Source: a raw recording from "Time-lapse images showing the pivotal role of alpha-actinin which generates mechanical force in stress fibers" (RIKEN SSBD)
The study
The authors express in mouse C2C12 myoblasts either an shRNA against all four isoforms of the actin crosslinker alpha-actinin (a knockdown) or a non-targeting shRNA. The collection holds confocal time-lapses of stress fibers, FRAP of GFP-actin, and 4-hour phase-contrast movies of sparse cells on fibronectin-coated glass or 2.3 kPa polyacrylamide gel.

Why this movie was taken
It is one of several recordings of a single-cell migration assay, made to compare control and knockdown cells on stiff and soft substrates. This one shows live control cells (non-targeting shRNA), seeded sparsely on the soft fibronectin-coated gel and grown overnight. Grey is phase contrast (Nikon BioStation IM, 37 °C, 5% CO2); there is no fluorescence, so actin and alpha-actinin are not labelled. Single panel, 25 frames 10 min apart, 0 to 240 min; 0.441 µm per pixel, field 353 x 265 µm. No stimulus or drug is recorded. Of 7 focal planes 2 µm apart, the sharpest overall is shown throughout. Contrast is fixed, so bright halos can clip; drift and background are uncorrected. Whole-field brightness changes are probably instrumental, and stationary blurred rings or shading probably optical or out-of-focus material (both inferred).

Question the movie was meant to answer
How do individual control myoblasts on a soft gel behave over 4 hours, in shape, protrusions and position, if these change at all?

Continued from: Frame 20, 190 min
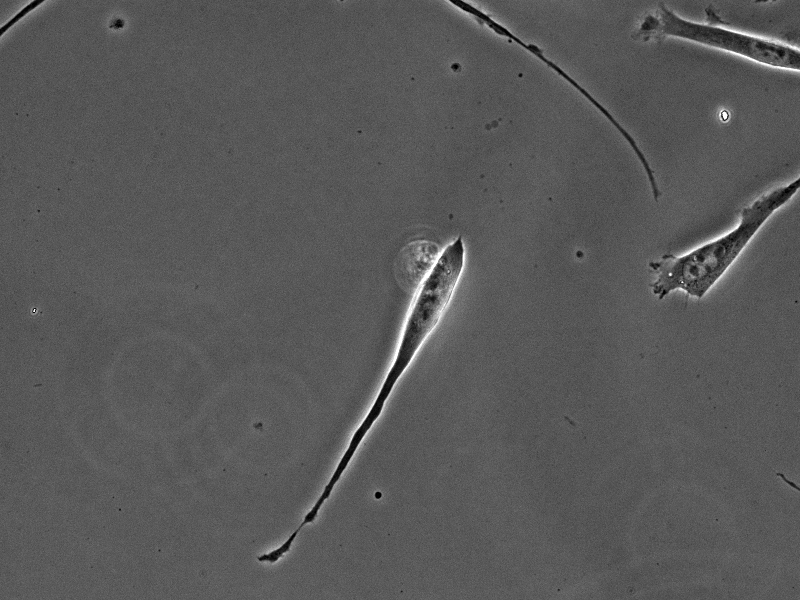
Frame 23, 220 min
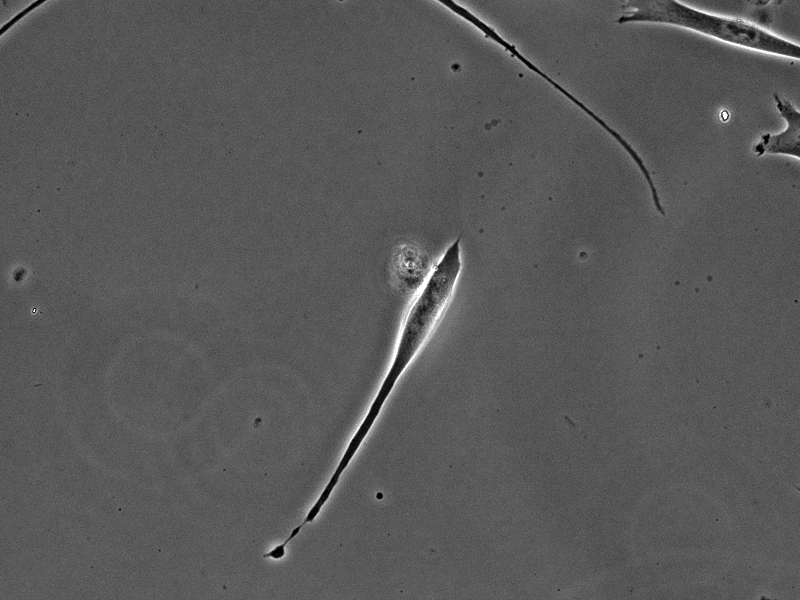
The neighbour has lost its remaining front grip and recoiled along its outer arm. Its nucleus jumped roughly 50 µm to the field edge by 200 min, leaving a blunt, concave rear, much faster than its earlier 20 µm slide. The front adhesions probably gave way together, letting myosin-driven tension pull in the body. It did not stay passive: by 210 min it had spread a thin lamella from this end, which by 220 min had collapsed into two folded spikes around a taut cleft.

The curved tail lengthened by about 8 µm, mostly in the last 10 min, while small side ruffles changed along it. This weakens my severed-fragment reading; a process of a cell outside the field now seems at least as likely.

The third cell's front broadened and advanced about 10 µm by 200 min, then held as its nucleus followed by about 16 µm.

The central myoblast stays stalled with its body in place, and its rear protrusion has condensed into a knob on a beaded thread, further weakening reversal. The round cell lies beside the myoblast, now mostly off its upper surface. Its grains have become sharper and its rings fainter, so it has probably settled nearer the focal plane; its smaller, granular look may also reflect degeneration.

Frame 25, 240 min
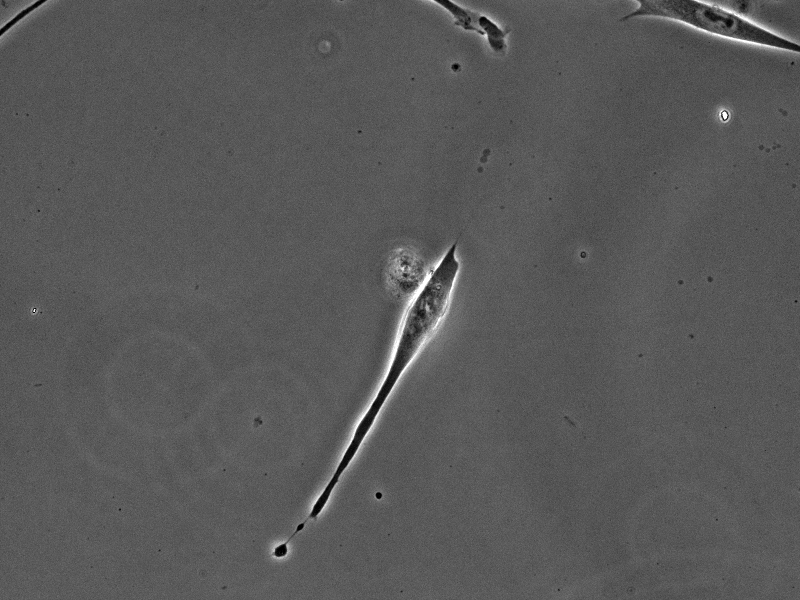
The curved process lost its grip and snapped back. By 230 min its arc had pulled straight, its tip still nearly in place, while the part nearest the field edge thickened and sprouted rows of dark beads, probably blebs or folded membrane. By 240 min it had withdrawn about 100 µm to a short, folded stub. Tension probably rose until the tip adhesion failed, then stored elastic tension and myosin retracted it. The snap does not settle whose process it was: in another control recording on this gel, the remnant of a broken tail also shortened, beaded and collapsed. Its earlier lengthening and ruffling still lean slightly toward a cell outside the field.

The neighbour withdrew its spikes and left the field by 230 min. The third cell's nucleus advanced about 11 µm as its fingered front drew to a taut point, so body movement outlasted front spreading.

The central myoblast stays put. Its front is slightly notched, and its rear knob has rounded and lost its spike, showing no reversal. Over four hours, these control cells protruded repeatedly but often lost ground when their grip failed. The soft gel may contribute, but this movie alone cannot test that.

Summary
Adherent myoblasts generally move by pushing out actin-rich lamellae, gripping fibronectin through integrins and contracting with myosin II. These control cells kept making new protrusions, but grip often failed. The central myoblast began broad-fronted, spread a flank lamella at 40 min, then cycled between short-lived fronts. With its rear mostly anchored, it lost its leading edge by 120 min, and after one failed attempt at 130 min it rebuilt no front. Its nucleus ended about 25 µm toward the tail, and the cell became a narrow spindle without reversing.

The neighbour instead carried its nucleus roughly 125 µm by 160 min, using competing arms while drawing out a long tail. It broke from a third cell's arm by 160 min, lost its tail thread by 190 min, recoiled about 50 µm by 200 min and left by 230 min. The paired cells at the right separated by 20 min. The third cell kept moving to 240 min. Failure of adhesions under myosin pull would explain these events, but neither was labelled.

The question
The movie answers this partly. Shape and protrusions clearly change: cells shift between broad, forked and spindle forms, and most broad lamellae are replaced within 10–20 min (40, 60, 80, 140 and 160 min). Position varies between cells. The neighbour travelled far before recoiling (0 to 200 min), the third cell advanced, and the central myoblast slipped backward (40, 120 and 240 min). Protrusion therefore did not guarantee travel. Only the central myoblast stayed fully in view, so typical speed or persistence cannot be judged. With no glass or knockdown cells here, the roles of softness and alpha-actinin remain untested.

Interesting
1. The round cell was drawn toward the central myoblast by 40 min, turning as it came, and then rode on it until it lay beside it late in the film. Retrograde actin flow could carry it (moderately sure). Viability dye, LifeAct and fibronectin-coated beads would test this; front collapse followed, but cause is unproven.

2. The thick process left when the neighbour's thread broke later lengthened, straightened and, by 240 min, retracted about 100 µm. It could belong to an off-field cell or be a severed tail that stayed contractile. In another control recording a tail broke the same way and its remnant shortened, beaded and collapsed; only the lengthening and ruffling here lean toward an off-field cell. A wider field with a membrane dye in mosaic-labelled cells would decide.

3. The central myoblast's rear became a knob on a beaded thread by 220–240 min. This could be membrane pearling as cortical actin weakens, or thinning before detachment (low confidence). Imaging actin and membrane, with laser cutting or blebbistatin, would separate these.

